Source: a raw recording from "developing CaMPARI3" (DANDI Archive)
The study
CaMPARI is a fluorescent calcium sensor that violet light converts permanently from green to red while calcium is high. It also dims reversibly when it binds calcium, the opposite sign to GCaMP. The authors expressed CaMPARI1 and candidate variants in mice with viral vectors and compared them by two-photon imaging.

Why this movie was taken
It is one of many recordings made to compare variants. It shows visual cortex of a living mouse (phpV13-4, about 60 days old), 120 µm deep by the recording's name, with variant 13 delivered by retro-orbital injection of a PHP.N-capsid virus. Excitation was at 950 nm. It was recorded during visual stimulation; type and timing are not stored. Left: fluorescence; active neurons should darken. Right: same area, dimming below each pixel's 85th percentile in this clip, in noise units, shown white. The clip covers 59.6 s in 150 frames, 0.4 s apart, each averaging 12 raw frames. It is a crop of a larger field, placed using the authors' traces, so not a random sample. It is smoothed, and motion and bleaching are uncorrected. Mottle is noise; movement, bleaching, stray light or vessel shadows can also show. Scale is not recorded.

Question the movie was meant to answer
Does fluorescence of this variant change during the recording, and if so where and when?

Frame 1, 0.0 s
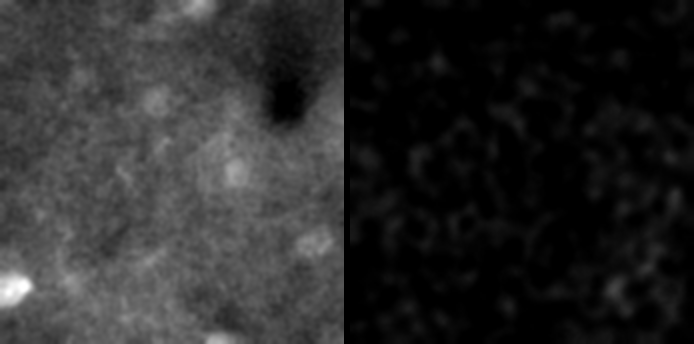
This is upper visual cortex in a living mouse, where neuronal cell bodies sit in a felt of dendrites, axons and synapses, the neuropil. At 120 µm the plane probably lies near the layer 1–layer 2 border, which would fit the few cell bodies here. The virus has made cells produce CaMPARI variant 13. In CaMPARI, a calmodulin–peptide pair is fused to a photoconvertible fluorescent protein. When a neuron fires, voltage-gated channels admit calcium, calmodulin grips its peptide, and the fluorophore dims; as pumps and exchangers clear the calcium, it brightens again. No violet pulse is described, so the experiment probes this reversible dimming during visual stimulation.

Several rounded, probably neuronal somata stand out modestly from a diffusely labelled neuropil. One much brighter cell at the edge may carry more sensor, or rest at lower calcium; brightness alone cannot separate these. The dark, elongated gap is probably a blood vessel, which contains no sensor and whose haemoglobin absorbs light.

At this moment most of the tissue is near its bright, low-calcium level: the dimming map holds only weak patches, none clearly filling a soma, and these are compatible with noise. Any response must therefore appear as darkening confined to a cell or shared by the neuropil, with uncorrected motion and bleaching as rivals.

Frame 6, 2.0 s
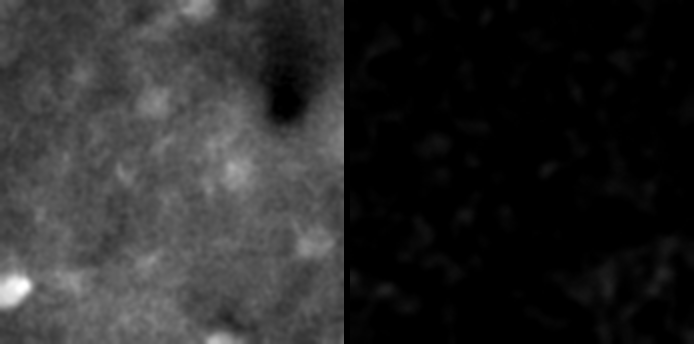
The neurons stay near their resting, low-calcium state: over these two seconds the neuropil brightens by about 1%, most somata change no more than their surroundings, and the bright edge cell changes only slightly. That fits little net calcium entry, although bleaching would also make the early part of the clip the brightest, so a quiet map is not proof of silence.

The one possible exception is the right-hand soma and the neuropil just below it. The patch of neuropil is already about 2% dimmer than the rest at the start and stays so, and the soma sits about 5% below its bright level at 1.6–2.0 s while the neuropil around it is barely 1% down. A small calcium rise in this cell and in nearby dendrites and axons could produce this, perhaps left over from activity before the clip began. It is only two or three times the noise in a single cell, so it is not yet a response. Movement is a weak alternative, because the tissue hardly shifts sideways and the flicker in cell outlines is about what noise alone would give.

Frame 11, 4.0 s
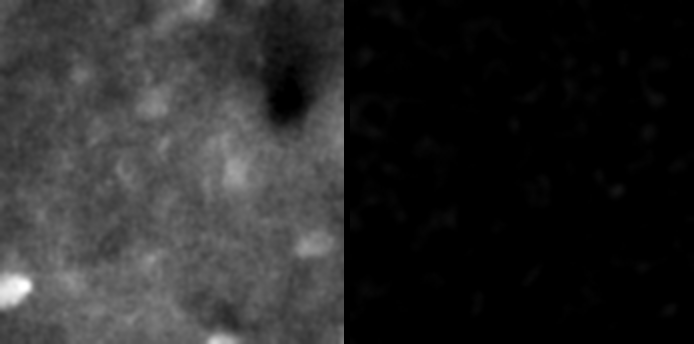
The neurons remain at their low-calcium level: no soma darkens as a unit, the bright edge cell is steady, and by 4.0 s the dimming map is nearly empty across both cells and neuropil.

The one change is recovery. The right-hand soma climbs back from about 5% below its bright level to that level by 3.2 s, and the faint patch of neuropil beneath it loses most of its extra dimming by 4.0 s. A recovery over one to two seconds could be calcium being pumped out of the cell and of nearby dendrites and axons, with calmodulin releasing its peptide and the fluorophore brightening again. It also argues against bleaching, which would not reverse. Cell positions stay fixed meanwhile, which makes tissue sliding back into place an unlikely cause, though a slow change in focal depth cannot be ruled out. The change is too weak to count as a response, and without stimulus times this quiet stretch cannot be called a failure to respond.

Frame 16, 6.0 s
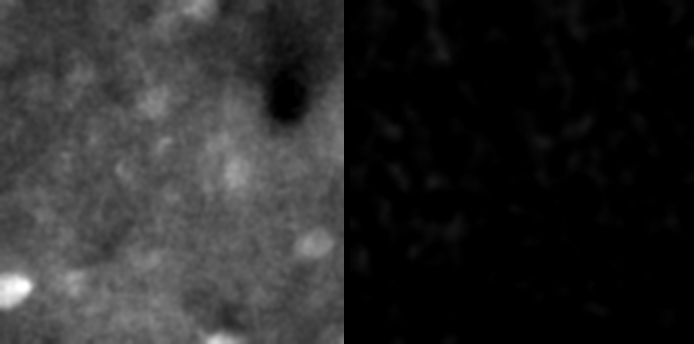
The neurons and neuropil reach their brightest, lowest-calcium level so far at about 4.8–5.2 s, when the dimming map is almost empty. The neuropil is then about 3% brighter than at the start, and the lower-edge cell also peaks, so bleaching has not dominated these first seconds.

From 5.6 s, weak dimming returns, and by 6.0 s the neuropil has lost nearly 2% of its brightness, with scattered patches mainly in the upper and left parts of the field. It fills no soma, and the bright edge cell changes no more than its surroundings. Calcium entering many dendrites and axons together could begin this way, but two frames of faint, broken patches are not yet a response.

Cell positions do not move over these seconds, and the small changes in cell outlines are no larger than noise produces, so nothing here points to movement. A small drop in excitation or a slow focal drift could still contribute. Dimming that grows while outlines stay put would favour activity.

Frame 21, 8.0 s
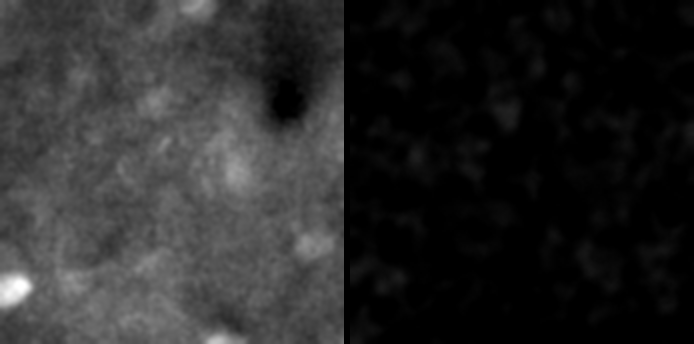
The neuropil dimming that began at 5.6 s rises and decays as a shallow shared wave. It deepens to about 2% below the bright level at 6.8–7.2 s and has begun to recover by 8.0 s. The patches that seem to rearrange from frame to frame are largely noise on top of this small common change. A weak volley of input, letting a little calcium into many dendrites and axons, would look like this, although 2% is too small to exclude a dip in excitation.

By 7.6–8.0 s, two probable somata dim a little more than the neuropil: the small one above and left of the central soma, by about 5%, and the right-hand one, by about 4%. Modest calcium entry could do this. Their positions and the vessel's edge stay put within the noise, so movement is not needed to explain it, but the excess is small and needs a clearer rise before it can be called a response. The bright edge cell changes by only about 1%, within its usual fluctuation.

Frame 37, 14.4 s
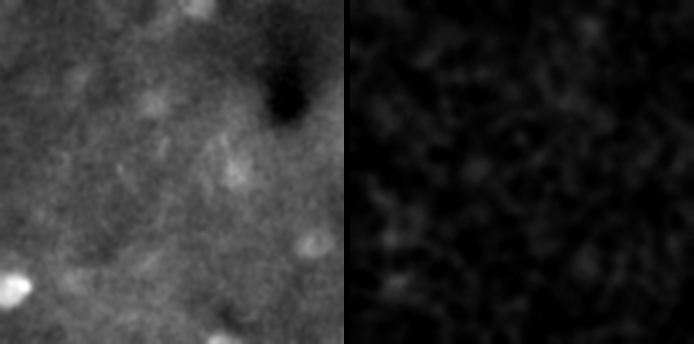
One neuron now gives the clip's first convincing calcium response: the small soma above and left of the central one. It drops steeply from 9.2 s, is dimmest at 10.4 s, when it has lost about 22% of its displayed brightness and sinks into the neuropil, recovers through 11–13 s and is back near its surroundings by 14.0–14.4 s. A burst of spikes probably opened voltage-gated channels and calcium-bound calmodulin dimmed the sensor. The slower recovery could reflect calcium extrusion, slow release by the sensor or continued firing; these frames cannot separate them.

Motion is a poor explanation, because the tissue stays in register while this one cell dims as a unit. Recovery rules out bleaching. The neuropil also dims, by about 4% at 10.0 s, as the cell starts to respond, but recovers by 12 s while the cell is still dim, so the soma's signal is not surrounding haze. The right-hand and faint upper-left somata dip weakly near 10.5–11 s, by 6–7%. At 14.4 s the neuropil begins to dim again without this cell. Whether a visual stimulus drove any of this is unknown.

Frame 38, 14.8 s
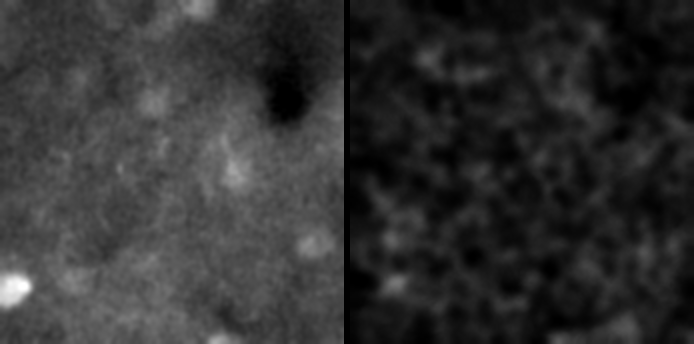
The neuropil dims across most of the field, and by 14.8 s it is about 6% below its bright level, the deepest shared dimming so far and a fall of nearly 7% in 1.2 s. A shared input admitting a little calcium into many dendrites and axons could produce such a broad, fast change. The bright edge cell loses only about 2%, which a simple drop in excitation would not do, and cell positions stay fixed, so movement is also a weak explanation.

Three somata begin to dim beyond this background in the same step: the lower-edge cell and the faint upper-left one fall to 9–10% below their bright levels, and the right-hand one to 8%. The excess over the neuropil is still small, so these may be the first moments of calcium rises in the cells, or only the neuropil around them.

The neuron that responded around 10 s dims no more than the neuropil, so its own calcium probably remains near rest and this is not a second burst in that cell.

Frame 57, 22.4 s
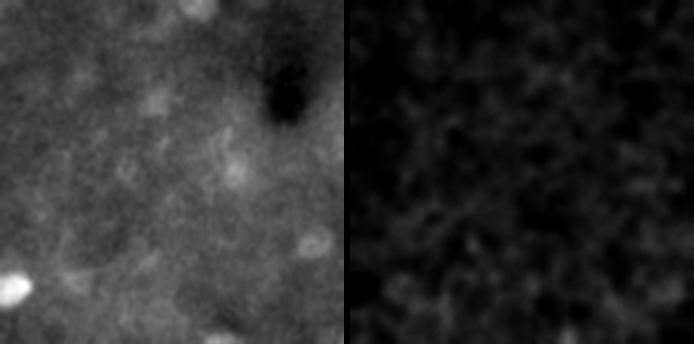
Several neurons take in calcium on top of a strong shared dimming. The neuropil bottoms at 15.2 s, nearly 7% down, and recovers by about 20 s. The faint upper-left, right-hand and lower-edge somata start with it but go about twice as deep, to 13–14%. The upper-left and right-hand cells are dimmest at 16–17 s, the lower-edge one stays dim until about 18 s, and all three recover by roughly 21 s. These cells probably fire during the same input that drives the neuropil.

The earlier responder keeps different timing. It follows the neuropil until 17.2 s, then dims separately to about 13% at 18.0–18.4 s, so its sensor had reset and reported a second, smaller burst; a trace remains near 21 s.

Cells that dim by different amounts and at different times while the tissue stays in register favour spiking over movement. The return to full brightness by 20.4 s argues against dominant bleaching. From 22.0 s the neuropil dims again, about eight seconds after the last onset, with the lower-edge cell already dimmer than its surroundings. Stimulus locking is unknown.

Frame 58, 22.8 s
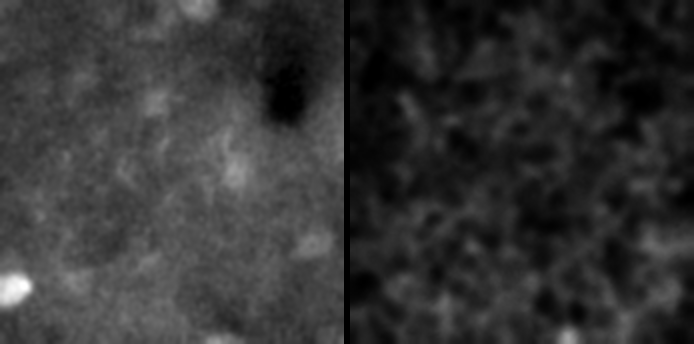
The neuropil dims further: the shallow dimming present at 22.4 s deepens to about 7% below the bright level, as deep as the dimming at 15 s. A shared input admitting a little calcium into many dendrites and axons could do this. The tissue stays in register, which makes movement unlikely; a dip in excitation cannot be excluded from one 0.4 s step.

Two somata clearly outrun this background. The lower-edge cell falls from 10% to 15% below its bright level in this single step and forms a compact spot, which suggests another calcium rise; the field cuts it off, so its full body cannot be checked. The right-hand soma falls from 7% to 11%. Its dimming spills past its outline, so part belongs to the neuropil around it, but the cell is losing more than that neuropil and is probably starting a rise of its own.

The neuron that responded near 10 s and 18 s shows only background-level dimming, so no new burst is evident. The bright edge cell changes no more than it usually fluctuates.

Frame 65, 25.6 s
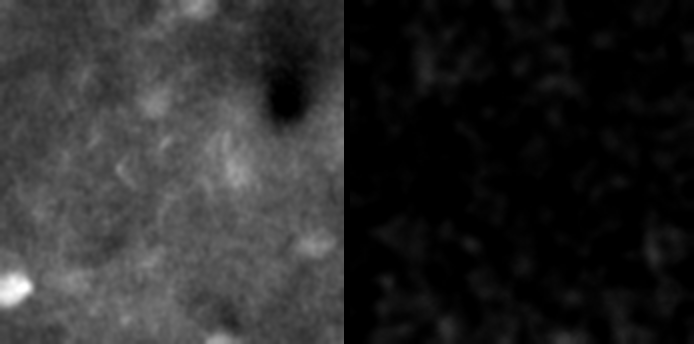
Several neurons complete a calcium response together with the neuropil. The lower-edge cell is dimmest at 23.2 s, about 17% below its bright level, the right-hand soma reaches 13% at 23.2–23.6 s as a compact patch over its body, and the faint upper-left soma reaches 10% at 23.6 s. The neuropil is deepest at 23.2 s, about 7% down. Spiking probably admitted calcium in the three cells while shared synaptic drive did so in dendrites and axons.

Clearance is gradual. By 24.8 s the neuropil has regained more than half of its loss, but the three somata are still 7–9% dim, and the upper-left and lower-edge cells remain near 7% at 25.6 s. Extrusion of a larger calcium load, continued firing or slow release by the sensor could make the somata lag. Recovery argues against bleaching.

By 25.6 s the right-hand soma's remaining dimming has narrowed to its border. The cell does not shift by more than a small fraction of its width, so this could be the last calcium in sensor-rich cytoplasm around a sensor-poor nucleus, though noise in so faint a signal could also shape it.

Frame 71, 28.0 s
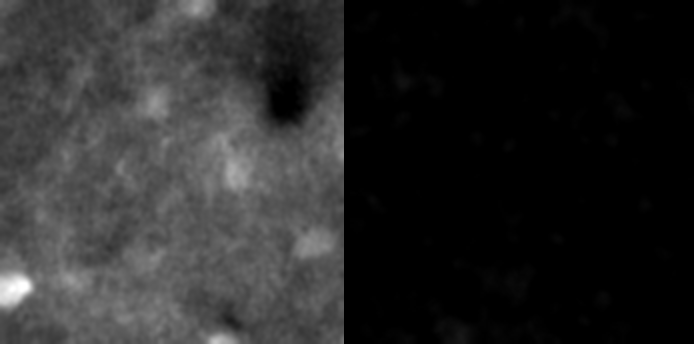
The neurons and neuropil settle back into their bright, low-calcium state. The neuropil reaches its full brightness by 26.8 s and the map is nearly empty at 28.0 s, so there is no sign of a new response here. Reaching this brightness again almost halfway through the clip also argues against dominant bleaching.

The last cells to recover are those that responded most. The lower-edge cell stays about 7% dim until 27.2 s and then returns to full brightness by 28.0 s, and the faint upper-left soma keeps a thin, weak streak until about 27.6 s. Slow calcium clearance or slow release by the sensor could explain this tail.

The right-hand soma's remaining dimming forms a rim at 25.6–26.4 s and then disappears as the cell looks fuller. Dim cytoplasm around a sensor-poor nucleus would make the cell body look smaller until its calcium is cleared, so the ring and the apparent growth fit a recovering cell. A slight change in focal depth could add to it, but neither the cell nor its neighbours move sideways by more than a small fraction of a cell.

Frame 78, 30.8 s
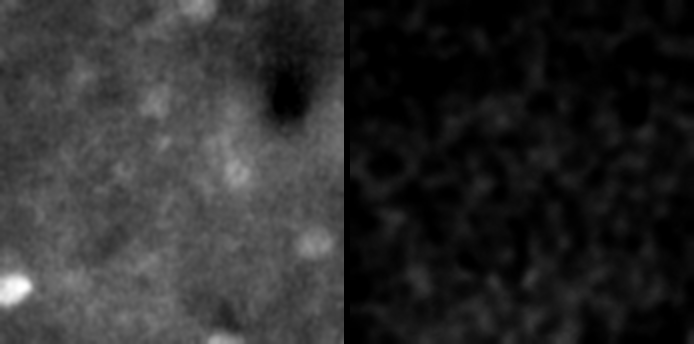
The neuropil dims again after its quietest stretch. It is at full brightness until about 29.2 s, falls from 29.6 s and is about 4% below its bright level at 30.8 s, more strongly in the lower part of the field. Modest calcium entry into many dendrites and axons could do this. The bright edge cell hardly changes, which a general loss of excitation would not allow, and the tissue stays in register.

Similar neuropil dimming began near 6, 14.4, 22 and now 30 s, so its eight-second spacing hints at a stimulus cycle. In earlier CaMPARI1 recordings from mouse visual cortex, gratings were shown for 4 s with 4 s or 8 s of grey between them (PMC9871923), and a 4 s gap would give this spacing, but timing is not stored for this clip.

The lower-edge cell and the faint soma beside the bright edge cell dim about twice as much as the neuropil, by 8–9%, and may be taking in a little calcium of their own. The neuron that responded near 10 and 18 s shows no separate burst.

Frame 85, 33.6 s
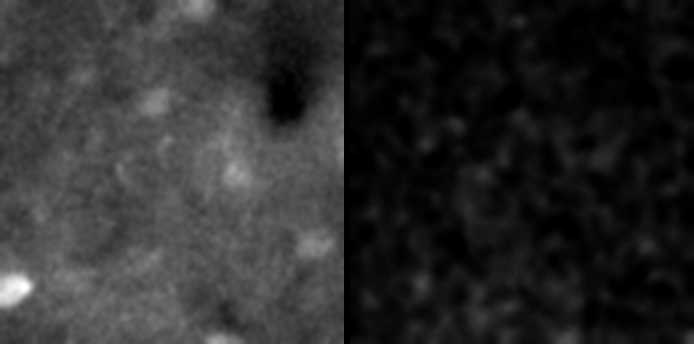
The neuropil stays dim, with only a partial easing between two shallow troughs. It is about 4% below its bright level at 30.8–31.2 s, recovers to about 3% at 32.0 s, and is back near 4% at 33.2–33.6 s. Dendrites and axons may be receiving one prolonged input, or a second small calcium load before the first is cleared. This is therefore a long, weak episode rather than a separate cycle, and it does not count strongly against the eight-second spacing of the main onsets.

Three somata dim somewhat more than the neuropil. The lower-edge cell remains about 8–10% down, the faint soma beside the bright edge cell reaches about 10% at 33.6 s, and the right-hand soma about 6%. These are small, probably real calcium rises, though each is close to the limit of what one cell's noise allows. The neuron that responded near 10 and 18 s is almost at its bright level and shows no new burst. Changes in cell outlines are close to what noise gives, and the tissue does not move.

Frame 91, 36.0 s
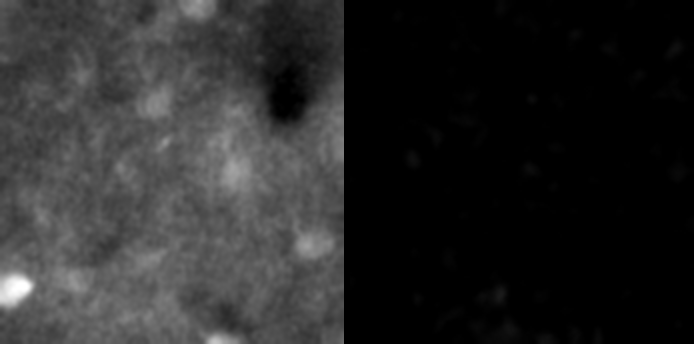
The neuropil returns to its bright, low-calcium state. Its dimming thins steadily from 34.0 s, is about 2% at 34.8 s and essentially gone by 35.6–36.0 s, with the last weak traces in the lower field. Calcium extrusion from many dendrites and axons, letting calmodulin release its peptide, could restore fluorescence over a second or so. Recovery this late again argues against dominant bleaching.

No neuron starts a clear new burst, but several recover with the neuropil. The faint soma beside the bright edge cell is dimmest at 33.6–34.0 s, about 10% down, and is bright again by 35.6 s. The faint upper-left soma dips to about 6% at 34.0–34.4 s and recovers by 36 s. The lower-edge cell returns from 10% to about 3% and is slowest to finish. These rise and fall as small calcium signals should, and cell positions stay fixed throughout.

Quiet points near 20–21, 28 and now 36 s fit the eight-second rhythm, but slow changes in brain state could recur similarly and stimulus times are missing.

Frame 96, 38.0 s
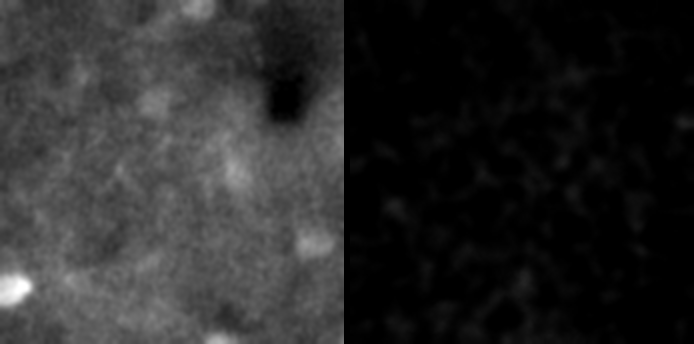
The neurons and neuropil stay in their bright, low-calcium state until 37.6 s, then a faint dimming appears across much of the neuropil at 38.0 s. A shared input opening calcium channels in many dendrites and axons could start this way, but it is one 0.4 s frame, about 2% deep and no stronger than earlier fluctuations.

The timing is the more informative part. Similar onsets came near 6, 14.4, 22 and 30 s, so this one falls where an eight-second cycle would put it and strengthens that idea, although a stimulus link is still a guess.

The tissue stays in register across the 38.0 s step, and cell outlines change no more than noise makes them, so movement is a weak explanation; an excitation dip remains possible from one frame. The neuron that responded near 10 and 18 s loses about 4% in this step, slightly more than the neuropil, which is too little to call a burst. No other soma dims as a unit.

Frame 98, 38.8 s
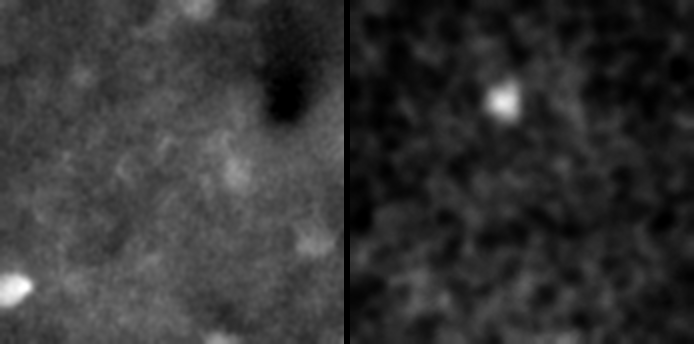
The neuron that responded near 10 and 18 s fires again, by the evidence of its sensor. Its soma is only about 3% down at 38.0 s, dims as a unit to about 12% at 38.4 s and to 22% by 38.8 s, when it sinks into the neuropil. A burst of spikes probably opened voltage-gated channels, and the calcium that entered bound calmodulin faster than the cell could clear it. The central soma stays visible, the bright edge cell loses only about 3%, and the tissue does not move, so this confined loss is not movement. Recovery is still to come.

The neuropil deepens over the same two frames to about 7%, among its strongest dimmings, so the onset at 38.0 s was not a single-frame flicker. The lower-edge cell and the faint soma beside the bright edge cell go further, to about 12–13%. Shared synaptic drive could link all of these.

The burst follows the neuropil onset within a second, whereas the earlier two peaked about four seconds after theirs, so this cell does not keep a fixed phase in the proposed eight-second cycle.

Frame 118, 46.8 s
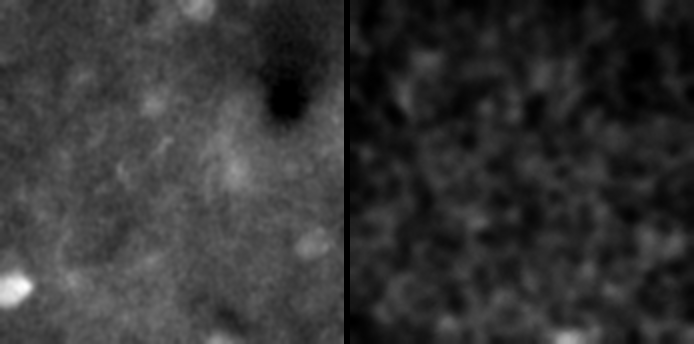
The neuron that began firing near 38.4 s completes its calcium response. It is dimmest at 39.2–39.6 s, about 28% below its bright level, holds a shoulder near 22% until 41.6 s, is halfway back by about 42.4 s and leaves only a trace at 44.0 s. Spikes probably kept admitting calcium for a second or two before extrusion won and calmodulin released its peptide, though slow unbinding by the sensor could also prolong the signal.

Two other somata respond with it. The faint soma beside the bright edge cell dims to about 15% at 39.6 s and recovers by 43.6 s, and the lower-edge cell dims to about 15% at 39.2 s and recovers over four seconds. Both go twice as deep as the neuropil, which bottoms at 7% and clears while the main responder is still strongly dim.

The neuropil's return to brightness by 43.6 s again argues against dominant bleaching. From 45.6 s it dims once more, about eight seconds after the last onset, reaching 7% at 46.8 s. The lower-edge cell falls to 17% with it, a new response despite the cut-off; the main responder follows only the neuropil.

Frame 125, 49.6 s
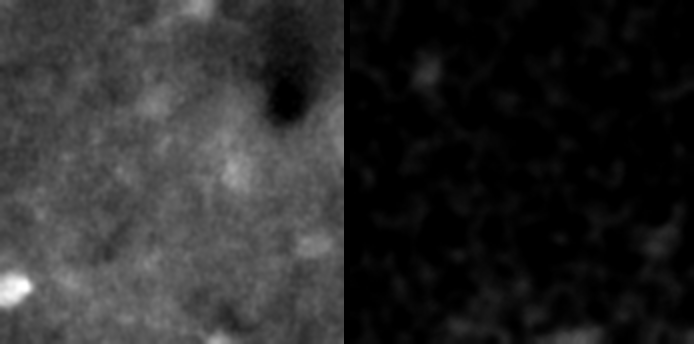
The neuropil returns toward its bright, low-calcium state while three somata lag behind it. It is still about 6% down at 47.6 s, 3% at 48.8 s and 2% at 49.6 s, as expected if dendrites and axons extrude a small shared calcium load.

The lower-edge cell stays at its deepest, about 17% down, until 48.4 s and is still about 10% down at 49.6 s. The right-hand soma holds near 11% until 48.4 s and is at about 7% by 49.6 s. The faint upper-left soma reaches 11% at 47.6–48.0 s as a compact patch and remains about 9% dim at 49.6 s. Each therefore carries a calcium rise of its own that outlasts the surrounding haze, through continued firing, a larger load to extrude or slow release by the sensor. The right-hand cell's dimming narrows to one border as it fades, but the cell does not shift, so a fading response is likelier than movement; the lower-edge cell is limited by the cut-off. The main responder shows no new burst.

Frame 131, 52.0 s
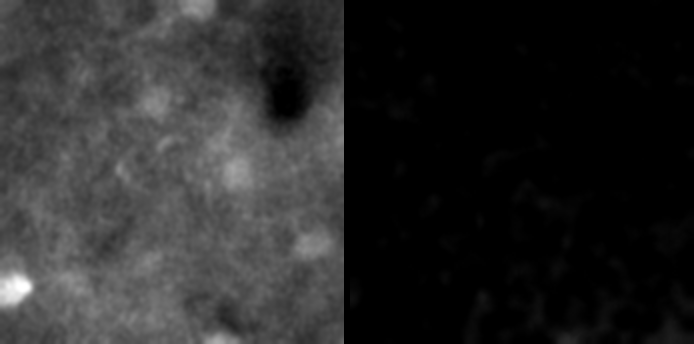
The neuropil returns to one of its brightest, lowest-calcium states: its residual dimming shrinks from about 2% to less than 1% and the map is nearly empty by 52.0 s. Calcium extrusion, with calmodulin releasing its peptide, could produce this gradual recovery. Such brightness late in the clip again argues against dominant bleaching.

The somata that responded finish more slowly. The faint upper-left soma holds about 9% dimming until 50.0 s and is back to about 2% by 52.0 s, so its dimming since about 47 s rises and recovers in one place, supporting a calcium response of its own. The right-hand soma recovers from 7% to about 3%. The lower-edge cell recovers least, from 10% to about 7%, so its calcium may still be raised when the neuropil has cleared, though the cut-off limits this. The faint soma beside the bright edge cell dips briefly to about 7% at 50.4 s, too weakly to call a burst.

Quiet states near 28, 36, 44 and now 52 s fit the proposed eight-second rhythm, but its link to the stimulus remains a guess.

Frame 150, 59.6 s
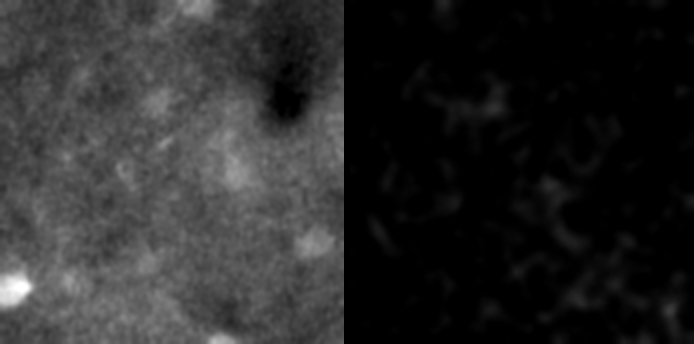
The visual cortex completes another shared cycle of dimming, and several neurons respond with it. The tissue is bright at 53.2 s; the neuropil falls from 54.0 s, is deepest at 55.6 s, about 8% down, and has recovered by 58.4 s. This onset again comes about eight seconds after the last. In anaesthetised and awake mice, neuropil responds to gratings more reliably than nearby somata (PMC5519560), so a stimulus cycle would fit, though its timing is not stored.

The lower-edge cell gives its strongest response: about 23% down at 56.0 s, when it nearly sinks into the neuropil, and still 9% down at 58.4 s. The right-hand soma, the one beside the bright edge cell and a small one below the faint upper-left soma reach 14–16%, the upper-left about 11%. The bright edge cell loses only 6% and nothing moves, so spiking and calcium entry are likelier than movement or lost excitation. The main responder dims less than the neuropil and skips this cycle.

By 59.6 s faint, thread-like patches remain, one touching the main responder, too weak to call a burst. Recovery this late shows that variant 13's dimming is reversible and that bleaching does not dominate.

